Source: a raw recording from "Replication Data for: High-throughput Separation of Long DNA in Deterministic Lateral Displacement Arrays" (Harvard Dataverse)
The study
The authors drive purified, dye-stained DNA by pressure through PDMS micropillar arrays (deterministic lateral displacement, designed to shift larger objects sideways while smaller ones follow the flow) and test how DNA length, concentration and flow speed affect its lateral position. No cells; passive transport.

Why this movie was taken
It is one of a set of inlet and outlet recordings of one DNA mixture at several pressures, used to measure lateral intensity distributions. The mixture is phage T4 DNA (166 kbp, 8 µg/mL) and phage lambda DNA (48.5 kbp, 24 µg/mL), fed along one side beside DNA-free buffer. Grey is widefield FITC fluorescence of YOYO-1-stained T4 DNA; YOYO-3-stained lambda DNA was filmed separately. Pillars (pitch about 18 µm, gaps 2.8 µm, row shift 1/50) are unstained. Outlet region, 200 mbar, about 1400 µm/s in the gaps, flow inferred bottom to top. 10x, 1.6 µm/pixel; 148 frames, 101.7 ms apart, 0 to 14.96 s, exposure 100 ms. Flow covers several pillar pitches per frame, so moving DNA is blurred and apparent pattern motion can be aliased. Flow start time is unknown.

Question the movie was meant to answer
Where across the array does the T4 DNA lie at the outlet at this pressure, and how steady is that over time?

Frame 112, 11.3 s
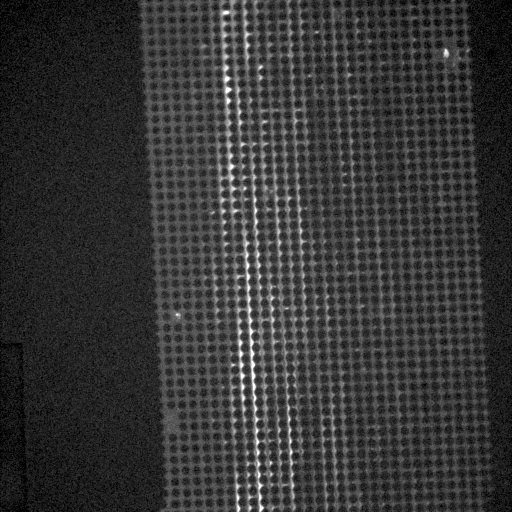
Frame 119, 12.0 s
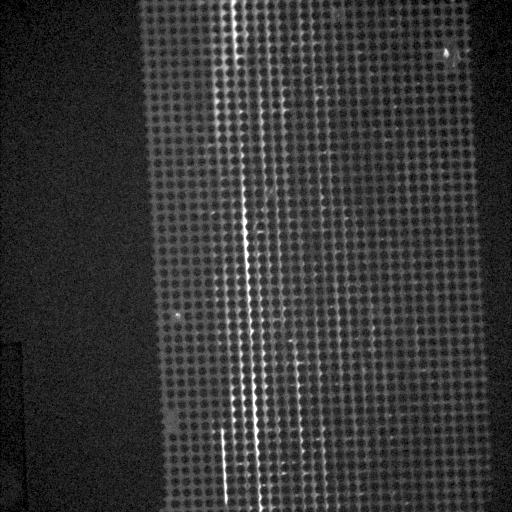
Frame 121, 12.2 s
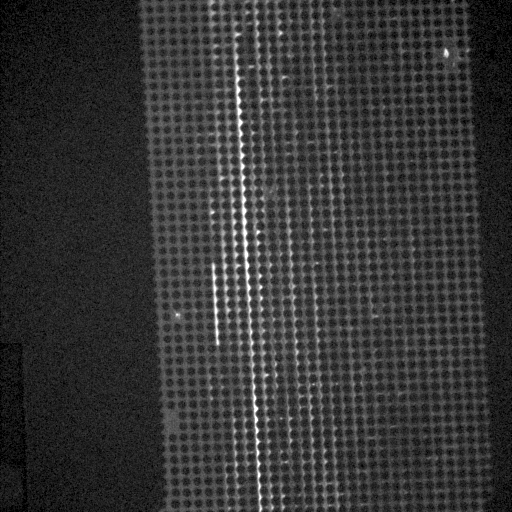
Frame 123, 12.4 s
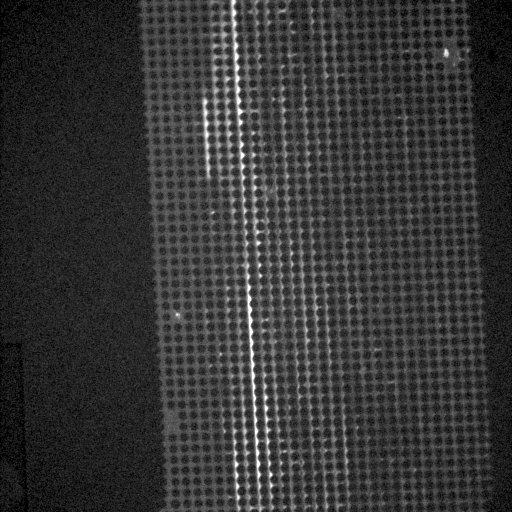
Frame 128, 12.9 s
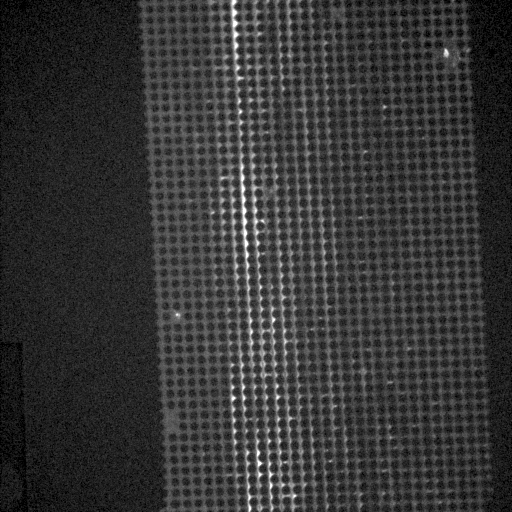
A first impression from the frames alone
Bright, compact objects that outrun the band and sit nearer the wall. Seen: each frame shows a sharp-ended streak about seven rows long, and successive streaks meet end to end (12.0, 12.2, 12.3, 12.4 s). Streak length nearly equals travel per frame, so the object is short along the flow, and it is about as bright as dense lanes. It holds one lane at a steady 1.3-1.4 mm/s. Inference: this is not a long stretched T4 molecule but a compact globule, aggregate or tangled cluster. Compact objects larger than the critical size should bump efficiently, explaining their position toward the wall. Brightness above one T4 would favour aggregates.

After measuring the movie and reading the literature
Bright compact specks that outrun sorted DNA
In one recording of DNA flowing through a size-sorting pillar array, five small bright specks each kept to one lane near a side wall, and four of the five moved faster than every lane of the main DNA stream measured in the same frames; what they are made of is not known.

What these specks are made of, and why they move fast, cannot be tested here: there is no single-molecule standard, short exposure, DNase control or two-colour recording.

The streaks themselves are real. With pillar columns aligned, object A crosses lane 5 in frames 118-125 at 82.1 px/frame and B crosses lane 2 in frames 78-85 at 82.5 px/frame. Streak length equals exposure travel within 2 px, whereas a fully stretched T4 molecule would add about 35 px. Three fainter isolated streaks behave alike. These five were selected by eye and fit.

In the same frames, 4 of 5 move faster than every DNA band lane: 1.1-1.35x the fastest and 1.2-1.7x the median. The fifth, at 65 px/frame, does not.

A and B are about 15 and 7 times as bright as isolated slow tracks, and brightness correlates with speed over 28 tracks in lanes 0-5 (0.74). Several measurements weaken the reading. Compact length occurs in 8 of 13 bright and 7 of 15 dim tracks; some bright tracks are slow; one 9.7k track is compact at 57 px/frame. At 100 mbar in the lambda channel 3 of 3 bright tracks are compact, but the brightest barely exceeds the average band speed and the correlation is not significant (n=7).

All five lie near the left wall. Injected bright copies would have been found on the far right, where none was seen, but mostly not inside the band. Wall-side preference may therefore partly reflect where such objects can be seen. Streaks also occur in the 1000 and 3000 mbar lambda movies (12 and 21 events), where length and relative speed cannot be tested. The T4 3000 mbar movie gave none but had no power.

Could data handling produce this? Not by averaging or projection: frames are consecutive, none is repeated, and streaks join end to end. Exposure blur makes the streak shape and hides the object's true form. The 15 s excerpts limit counts, and gamma and a few saturated pixels affect brightness.

Best reading for A and B: compact particles, probably above the 0.6 um critical size, on fast streamlines; clumped DNA or unfiltered debris are both plausible. The nearest opened work, PMC12177873, already predicts that large particles are displaced and fast. The source paper does not report these objects; its 'super-molecule' is the closest idea. New here is only an example, of modest interest.

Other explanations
1) Single fully stretched T4: about 0.02 for A and B; excess -1 to -2 px vs about 35 px expected. 
2) Single coiled T4: about 0.05 for A and B, about 0.3 for the dimmer three. For: dim slow tracks are also compact (7 of 15), so length alone does not separate coil from clump. Against: brightness of A and B 7-15x isolated tracks, uncalibrated. 
3) Non-DNA dye-binding or autofluorescent particle: about 0.35. For: bright, steady; DNA and dye stocks were not 0.2 um filtered; similar streaks in both filter sets. Not testable in separate recordings. 
4) Short transient packet of band DNA (paper's 'super-molecule'): about 0.15. For: some bright slow tracks in frames 133-148 are the band front shifting wallward. Against for A and B: sharp ends, no spreading over the field. 
5) Imaging artefact or aliasing: below 0.01; streaks join end to end over 5-7 frames.

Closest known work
PMC12177873 (opened, passages) is nearest: theory and simulation of rigid spheres in slanted pillar lattices; supercritical particles are displaced, and larger ones consistently have high velocities. Same trend; differs in being simulated rigid spheres, with 5-10% quoted for ordinary pillar columns. What is left as new is only an example: stray compact objects in a DNA experiment, 4 of 5 faster than the DNA band. 
PMC9611613 (opened): same data; lateral distributions and the super-molecule idea, no individual objects. 
PMC10893274 and PMC10603618 (opened, keyword passages only, no matches): DNA waves per abstract, a band phenomenon. 
PMC7770818 (not opened): review.

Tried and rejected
Matched filter over all lanes: A ranked first, but most other hits were band structure. Lateral width: A and B 2.8-3.3 px, band 3.0-3.7 px, near the optical limit. Right-lane single-molecule calibration: only 2 spots. Speed ratios from movie-average band speed (my first version, 1.3-1.7x, about 3x for A's own lane) replaced by same-frame speeds, because the band is faster in A's frames. Length as a test of bright against dim tracks: does not separate them. My earlier claim that lambda streaks lie near the wall at all pressures is dropped: background scatter in the lambda band is many times larger, so events there would be missed, and 9 of 21 events at 3000 mbar are in lanes 7-8. T4 3000 mbar movie: no power. Six literature searches found no report of such objects.

